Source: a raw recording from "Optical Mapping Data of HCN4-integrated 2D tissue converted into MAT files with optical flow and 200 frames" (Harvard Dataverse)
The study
A deposit of 25 high-speed optical mapping recordings of cultured 2D cardiac tissue described as HCN4-integrated (HCN4 is a pacemaker channel). The project README lists neonatal rat ventricular cardiomyocytes and calcium imaging; both are inferred to apply here. The authors also computed optical flow, not shown here.

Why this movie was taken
It is one of a series, and most movies with the same code appear to be repeat recordings of one tissue; the code is undocumented (perhaps dish or camera position). Single panel. Grey level is the authors' normalised signal, with a 3 x 3 pixel spatial filter listed: brighter means higher intracellular calcium (inferred). It shows change over time, not anatomy or single cells. Baseline was removed, apparently by a temporal high-pass filter, so darkening after a bright phase may be a filter effect; dark grey can be resting tissue or no tissue. The 300 frames are each the mean of 2 stored frames (201-800 of 4,000), 164 x 164 pixels enlarged 2x, fixed contrast -0.4 to 1.0. Frame rate, pixel size, indicator, HCN4 cell location and any pacing or drug are unknown. The excerpt was not chosen for its content and may be uneventful.

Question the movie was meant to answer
Does the calcium signal change across this tissue during the excerpt, and if so where, when and in what pattern?

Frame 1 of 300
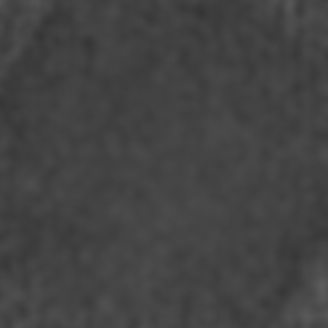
The system is a sheet of cultured heart muscle cells, probably neonatal rat ventricular myocytes, joined by gap junctions so that excitation in one cell depolarises the next. In such sheets each action potential opens L-type calcium channels, the entering calcium triggers ryanodine receptors to release more from the sarcoplasmic reticulum, and SERCA and the sodium-calcium exchanger then clear it. A travelling action potential therefore appears as a calcium wave with a steep front and a slower decay behind it. HCN4 carries the inward "funny" current that depolarises pacemaker cells between beats, so cells bearing it could act as a local trigger, though their position here is unknown. The recording asks whether calcium rises across this sheet, where it starts, and whether it spreads as a wave, re-enters or fires everywhere together.

At this moment the tissue shows no sign of activation: the signal sits close to the normalised zero nearly everywhere, with only faint mottling and slightly brighter patches toward some corners, and no front divides active from resting cells. The likeliest reading is a diastolic interval, with calcium pumped back into stores and the cells excitable. One frame cannot separate that from silent tissue or cell-free areas, since baseline removal makes them look alike.

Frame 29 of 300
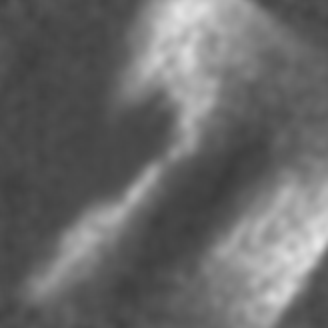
The sheet has fired from a focal source, and the resulting calcium wave now spans much of the tissue, so the earlier quiet was rest in excitable cells, at least where the wave has passed. Calcium first rose in a small patch just off centre by frame 10, then spread as a narrow ellipse along one diagonal, lengthening roughly six times as fast as it widened between frames 12 and 18. Such anisotropy probably reflects aligned, elongated myocytes, which meet fewer junctions per distance lengthwise. The trigger could be HCN4-bearing cells, but point pacing would look similar.

By frame 20 the centre had opened into a ring as cells behind the front cleared calcium, though filter undershoot may deepen that dark core. The two flanks now differ. Toward the lower right, fast limbs have run round both ends of a resting pocket, and excitation wrapping in from those ends has filled it as a broad band by frame 29. The opposite flank creeps and stays thin, as slow conduction would make it. At the top, excitation has overtaken this slow segment, leaving a notch of unactivated tissue, perhaps from weaker local coupling or excitability.

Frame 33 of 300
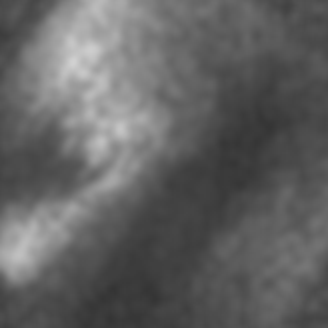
Excitation is now filling the notch from its far side. The upper front has swung around the slow segment and run leftward and down the presumed fibre axis, while the slow flank barely advanced until about frame 31. By frame 33 the two fronts have merged along most of the gap, leaving an unactivated pocket only at the left. Since the notch cells did raise calcium, they were excitable. The delay there more likely reflects slow transverse or weakly coupled conduction than failed excitability, which refines my earlier guess.

Where the fronts meet they should extinguish each other, since cells behind each are still refractory. A curling front like this can start re-entry if it finds recovered tissue, but the core stays dark and nothing has re-entered it so far.

Meanwhile, the lower-right excitation has run out to a sharp limit at that corner and the cells behind it are dimming, consistent with SERCA and sodium-calcium exchange clearing calcium, with baseline filtering possibly exaggerating the fall.

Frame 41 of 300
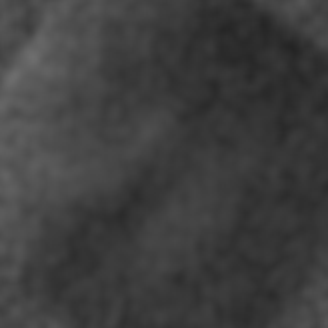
The first wave has run out of excitable tissue and died. The two fronts closed the last unactivated pocket by about frame 35, and no wave emerged from the collision, as expected when each front meets the other's refractory cells. So the curling front did not become re-entry. Calcium then fell over the following frames, last on the left where cells fired latest, so recovery follows activation order.

At the upper left the front ended at a sharp, nearly straight limit, brightest in frame 35, with no response beyond it. The upper right corner likewise stays near zero while adjacent tissue darkens below it, and the lower-right excitation stopped at a similar line. These limits run parallel or perpendicular to the fast axis, so they probably mark the sides of a square sheet with its myocytes aligned along one side, where excitation stops for lack of cells. A square holder or mask could look similar.

The darkening below the corner is probably filter undershoot. The slightly lighter centre fired first and weakly, so it has had longest to recover from a shallow trough; it is not a new beat.

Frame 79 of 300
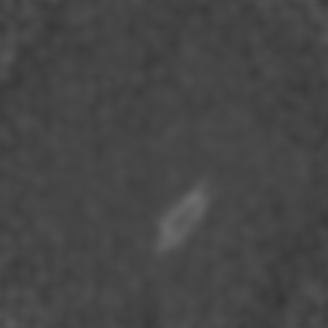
The sheet has rested and is now firing a second beat from a small focus just off centre, the same region that launched the first. Calcium there was near baseline at frame 73, begins to rise at about frame 76 and by frame 79 forms a short ellipse along the earlier fast axis, so the presumed fibre alignment again shapes the spread. A return about 66 frames after the first, following a quiet interval, fits a repeating focal trigger rather than re-entry. HCN4-driven pacemaking or regular point pacing could both produce it.

The ellipse already has a dimmer core, although calcium there is barely past its peak. Cells at the focus therefore give a weak signal, about a fifth of that in well-activated distant tissue during the first wave. They may release less calcium, hold less indicator or lose current to resting neighbours.

Before this, the darkened tissue returned to baseline from the centre outward and last at the upper-left margin, following activation order. Sharp dark borders at the upper-left and lower-right corners strengthen the reading that these are edges of the sheet.

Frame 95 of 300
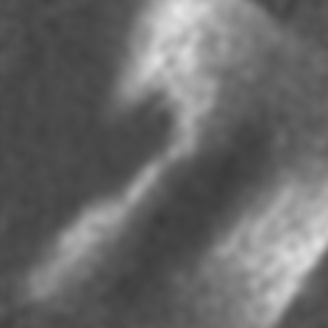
The second beat is following nearly the same route as the first, so its path is probably set by lasting tissue structure. From the focus, calcium rises fastest along the presumed fibre axis, reaching the upper-right rim by about frame 90, while the flanks stay thin and creep. The upper front again swings round toward the left, leaving an unactivated notch beside the slow flank. A repeat here favours a fixed conduction delay over chance.

Toward the lower right, the two fast limbs bracket a resting pocket at frame 92, which has filled by frame 95, so excitation again wraps in from both ends.

Cells at the focus have lost most of their signal by frame 84, and the dark core widens behind the moving band. Their calcium nevertheless stays above half its peak for about five to six frames, slightly longer than the four or so seen in distant tissue. The focal signal is therefore weak rather than brief. No front has re-entered the core.

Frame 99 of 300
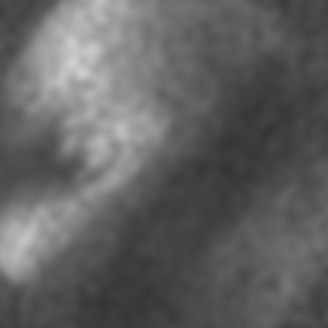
The second beat is now closing its slow gap, as the first did. The upper front sweeps left and down while the slow flank creeps, so the resting notch shrinks from its upper end like a zipper. By frame 99 the fronts have joined along most of it, leaving a pocket at the left still resting, much as at frame 33. This repeat after about 66 frames supports a stable activation route.

The upper front covers far more tissue across the presumed fibre axis than the slow flank does in these frames. Transverse coupling alone therefore explains the flank poorly; cells there are probably also weakly coupled or less excitable, though an oblique front could exaggerate the contrast.

Excitation has reached the nearly straight upper-left limit, again consistent with an edge of the sheet. Calcium at the lower right has fallen towards baseline, and no front has re-entered the recovering core.

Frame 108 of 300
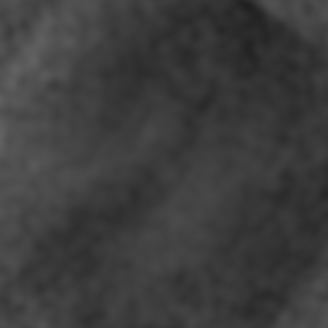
The second beat has burned out the way the first did: its last resting pocket, at the left, filled by frame 101, and no wave emerged from the collision. The first beat closed by about frame 35, so the whole sequence, including the delay, repeats about 66 frames later.

Calcium peaks at the upper-left limit in frame 101, as it did in frame 35, and the signal is stronger in a narrow strip along this edge than just inside it. Cells at the sheet's edge have no downstream neighbours drawing current, so they may fire more strongly and together. Since this strip is most obvious here, where the wave ends, normalisation or contraction at the edge could also brighten it.

A narrow bright seam marks the slow flank in frames 101 to 103, beside tissue already dark. Neighbouring cells there fired at clearly different times, which fits slow conduction meeting the late front. The left then fades to near baseline by frame 108, consistent with calcium clearance. The faintly lighter central band along the presumed fibre axis, first to fire, is probably recovering from a shallow filter undershoot, not starting another beat.

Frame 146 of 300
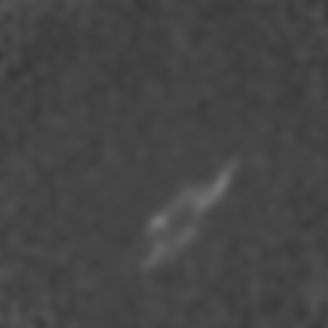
The sheet has recovered and is firing a third beat from the same off-centre region. After the second beat, the darkened tissue returns to baseline from the centre outward, last at the upper-left edge near frame 121, and is nearly uniform by frame 133. A faint calcium rise then appears in a small patch at frame 140 and becomes a narrow, irregular loop along the presumed fibre axis by frame 146. The patch first rose at about frame 76 on the second beat, so the interval is about 65 frames, close to the 66 before it. Such regularity suits a stable focal trigger, but HCN4-driven pacemaking and point pacing remain indistinguishable.

The loop's dim core lies about where the faint patch appeared. Those cells therefore do signal, but weakly, and their calcium is already falling by frame 146. The loop's uneven limbs, forked toward the lower left, suggest patchy coupling or cell density around the focus.

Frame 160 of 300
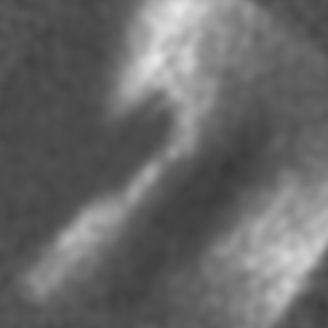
The third beat is following the established route: by frame 160 it has reached nearly the state seen at frame 95, about 65 frames earlier, so the path now holds over three beats and the interval has changed by only about a frame. The uneven loop smooths into a closed ellipse by frame 148, so its early fork was probably a brief local delay at most.

Excitation runs along the presumed fibre axis to the upper-right rim by frame 153, then turns along it toward the upper left. Both flanks stay thin until about frame 155. Calcium transients last nearly as long everywhere, so a slow front makes a narrow band and a fast one a broad band. That explains why the loop near the focus is thin, but not why it is faint: each cell there also reaches a lower peak.

At the lower right, a resting pocket enclosed by active tissue at frame 158 fills by frame 160, supporting wrap-in from both ends. The opposite flank still creeps beside its resting notch. Calcium at the upper right is already falling, and nothing has re-entered the core.

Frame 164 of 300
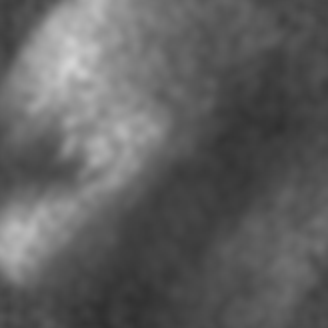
The third beat is closing its slow gap, and frame 164 matches frame 99, keeping the 65-frame spacing. The upper front sweeps left and down while the middle of the slow flank creeps, until only a thin unactivated strip separates them in frame 163; by frame 164 they have joined there, leaving a resting pocket at the left.

The leading edge of the upper front is drawn into streaks along the presumed fibre axis, clearest in frames 161 and 163. They probably mark strands of aligned, well-coupled myocytes firing slightly before their neighbours, which supports the fibre reading. The flank's lower-left end also broadens and swings upward by frame 164, so excitation approaches the pocket from both ends rather than only zipping down from the top.

Excitation reaches the straight upper-left edge between frames 162 and 164, more than doubling its speed over the last stretch, a late quickening expected where cells have no downstream neighbours to charge. Lower-right calcium falls toward baseline, and nothing re-enters the core.

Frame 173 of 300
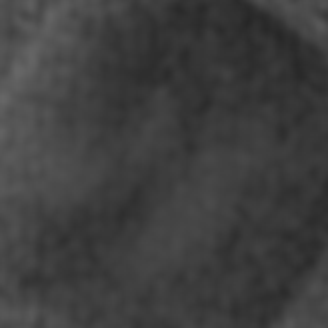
The third beat has ended by collision like the first two, and the sheet is now relaxing. Excitation pinches the left pocket to a dim strip in frame 165 and fills it by frame 166. No new wave emerges, as expected if the cells on both sides are refractory. The upper-left edge peaks in frames 165 and 166, as the pocket closes, and its outermost strip fades last, so excitation ran outward and stopped there.

By frame 173 calcium on the left is close to baseline, about seven frames after its peak. This fall takes a small part of the 65-frame cycle, leaving long rest before the next trigger, though baseline filtering may shorten it. A lighter central band beside a darker strip along the former slow flank again fits recovery following activation order.

Corners on the right stay near zero beyond nearly straight borders of darker tissue. These borders lie parallel or perpendicular to the fast axis, supporting a square sheet with aligned myocytes, although a square optical mask could look similar.

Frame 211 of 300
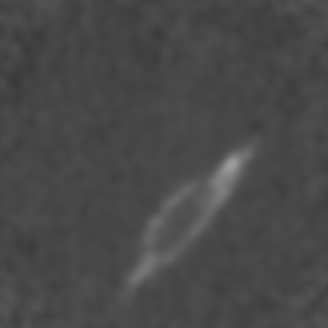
The sheet has recovered and is firing a fourth beat from the same off-centre focus, about 63 frames after the third, against about 66 and 65 before. Tissue darkened after the third beat returns to baseline from the centre outward, lingering in a strip at the upper-left edge through frame 192. By frame 198 the sheet is nearly uniform, with no calcium ramp at the focus. Any HCN4-driven diastolic depolarisation would be a voltage change, so its absence here does not exclude it. A shortening interval fits fixed-rate pacing less well than a spontaneous trigger.

Calcium first rises at about frame 203 as a small elongated patch, and by frame 211 excitation forms a loop with tapered ends, roughly four times longer than wide, reaching along the presumed fibre axis in both directions. The patch cells have lost most of their signal by then, after a transient that was weak but not unusually short. Current drained into resting neighbours may limit it, or these cells may release less calcium or carry less indicator. The upper-right end is brightest, probably because more cells fire together as conduction speeds up there.

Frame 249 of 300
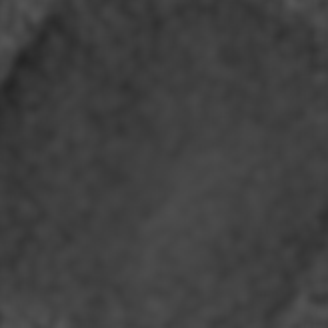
The fourth beat has crossed the sheet by the established route, burned out and left the tissue relaxing, so the path now holds for four complete beats while the interval has shortened from about 66 to 63 frames. Excitation reaches the upper-right rim by frame 217, sweeps back beside the slow flank by frame 224, and by frame 229 fills the left and peaks at the straight upper-left edge. No wave emerges afterwards.

At frame 217 both flanks are similarly thin and nearly parallel, so transverse conduction is probably slow on both sides. The focus lies nearer the lower-right edge, leaving less tissue there for excitation to fill from the ends. This geometry may explain much of the left-sided delay, weakening my idea of specially poor coupling in that flank.

Calcium on the left has largely fallen by frame 236. Tissue darkened at frame 243 is lightening from the centre by frame 249, lingering darkest at the upper-left edge, again following activation order. The focus shows no new rise yet; a fifth beat would be expected near frames 266 to 269.

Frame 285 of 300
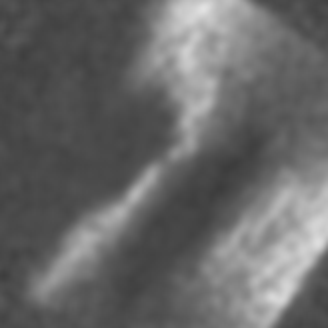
The sheet has recovered and fired a fifth beat from the same focus along the usual route, about 63 frames after the fourth. Calcium is near baseline everywhere at frame 261, begins to rise in a small patch at frames 265 to 266 and forms a tapered loop by frame 273. The interval equals the one before it, and both are shorter than the first two, which were about 66 and 65. A drifting interval suits spontaneous firing, such as HCN4-driven pacemaking, better than fixed-rate pacing; spontaneous beat intervals also vary in other ventricular cell cultures (PMC9541716).

Excitation reaches the upper-right rim by frame 279, with both flanks thin. By frame 285 the lower-right tissue has fired out to its edge, in streaks that fit aligned myocytes, while the upper-left flank has advanced only slightly. Proximity to the lower-right edge may explain this difference. The slow flank is thinnest and faintest near where it meets the upper front, so coupling there may still be locally weak. The core has darkened without re-entry, and the left still rests.

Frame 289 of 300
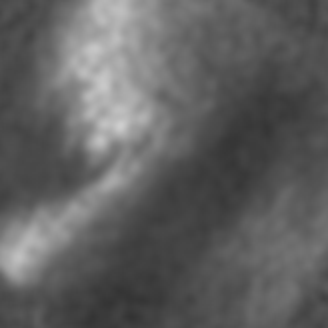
The fifth beat is closing its slow gap by the usual zipper, with the left still to fire. The upper front runs down the presumed fibre axis alongside the slow flank, forming a hook in frames 286 and 287. A narrow slot of resting cells lies between them and fills from its upper end, leaving a thin remnant and the left pocket at frame 289. Fast conduction along fibres and slow conduction across them would produce such a slot.

The flank's faint segment becomes continuous by frame 287, so conduction there was weak or delayed, not blocked. Its lower-left end reaches the left by frame 289, so excitation approaches the pocket from both sides.

This stage matches frame 226, 63 frames earlier, so the fifth wave is crossing the sheet on the same schedule as the fourth, and only the timing of the trigger has changed since the first beats. Calcium at the lower right falls within four frames, and no front has re-entered the dark core.

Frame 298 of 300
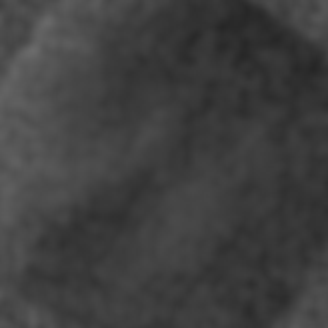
The fifth beat has ended by collision like the others, and the sheet is relaxing. By frame 291 the fronts enclose a small resting pocket at the left, crossed by streaks along the presumed fibre axis; it fills by frame 292 as calcium peaks at the straight upper-left edge. No wave emerges, as expected if cells on both sides are refractory.

That peak comes about 63 frames after the fourth beat's, near frame 229, while the trip from first focal rise to the last cells takes about 25 frames in all five beats. The shortening from about 66 to 63 frames therefore arises at the trigger, not from faster conduction, which favours spontaneous firing over fixed-rate pacing.

A thin seam along the former slow flank outlasts the darker core beside it through frame 293, again marking late-firing cells against early ones. By frame 298 calcium is near baseline, slightly higher at the left, and the lighter central band fits recovery from filter undershoot. Across the excerpt, the tissue fired five focal beats along one stable route, without visible re-entry.

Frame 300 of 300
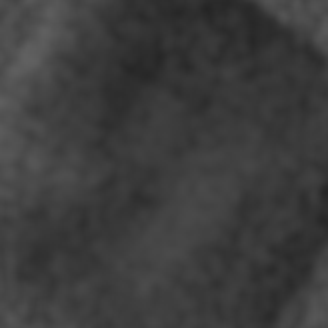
The sheet is still relaxing after its fifth beat, and the last cells to fire are the last to finish clearing calcium. The left loses most of its slight remaining excess between frames 298 and 300, leaving a faint residue along the straight upper-left edge, where the wave stopped. The darkest tissue shifts outward, from the former slow flank toward the upper left, while the lighter central band widens behind it. This resembles a trough trailing each cell's transient in activation order, probably filter undershoot rather than calcium below its resting level.

The focus shows no new rise. At the established interval of 63 to 66 frames, the next beat would begin near frame 330, beyond the excerpt.

The tissue's calcium signal therefore does change, as repeated focal waves that spread fastest along one axis and end at the upper left. Their slight irregularity hints at spontaneous firing, but cannot show whether HCN4 drives it.

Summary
The tissue behaves as an electrically coupled sheet of heart muscle cells, probably neonatal rat ventricular myocytes, driven from one small off-centre focus. An action potential passing through gap junctions would trigger calcium release in each cell, followed by clearance into stores and out of the cell. Five beats occur. Focal calcium first appears near frames 10, 76, 140, 203 and 266, and the last cells fire near frames 35, 101, 166, 229 and 292. Each wave begins as a narrow ellipse (frame 79), running fastest along one diagonal, probably the fibre axis. Excitation reaches the upper-right edge and sweeps back beside a slow, thin flank (frame 160), while the lower-right tissue fills from both ends. The upper front and slow flank then merge, the left fires last, and the wave dies, presumably among refractory cells and at the tissue edge. The corner limits are nearly straight and parallel or perpendicular to the fast axis, as in a square sheet of aligned cells, though a mask could look similar. Recovery follows activation order. The darkening during recovery is probably filter undershoot (frames 249 and 300).

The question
Yes. The movie answers clearly that the signal changes, and where, when and in what pattern. Five focal waves recur at intervals of about 66, 65, 63 and 63 frames, each taking about 25 frames to cross the tissue. Frames 79, 146, 211 and 273 show early loops at the focus; frames 95, 160 and 224 show the split fronts; frames 35, 101, 166, 229 and 292 show the late left-sided activation. I saw no re-entry.

It answers the cause only partly. The drifting interval, with unchanged crossing time, argues against fixed-rate pacing. Two other recordings of what appears to be the same tissue start at the same focus at longer, also varying intervals (about 69 to 71 and 77 to 83 frames). None of this shows that HCN4 drives the focus. Without frame rate and pixel size, heart rate and conduction velocity cannot be given.

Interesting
1. The focus gives a weak calcium signal, about a fifth of that in distant tissue, but not a brief one (frames 79 and 211). Signal strength and conduction speed both rise away from it. Resting neighbours may draw current from it, the known problem of a small pacemaker driving a large sheet (PMC6864514), or its cells may differ or hold less indicator. Low confidence in the cause. Test with unfiltered data, simultaneous voltage imaging and HCN4 staining.

2. The interval shortens by about 4 percent, the same at the focus and in the last cells, so the change lies at the trigger. Fairly sure it is real; moderately sure it means spontaneous firing. Test by timing beats in all 4,000 stored frames, checking for pacing records, and applying ivabradine, which slowed HCN4-overexpressing human cardiomyocytes (PMC8973792).

3. Slow conduction surrounds the focus on both sides, and the upper-left flank is thin and faint (frames 160 and 285), yet never blocks. It could be weak coupling, low excitability or simply transverse conduction. In another recording a faint signal creeps through this central area between beats before a wave emerges beside it, so a slow hidden path, even concealed re-entry, is conceivable there. Averaging the beats here shows no such precursor. Test by pacing from several sites, then staining connexin 43 and fibre orientation in the same dish.

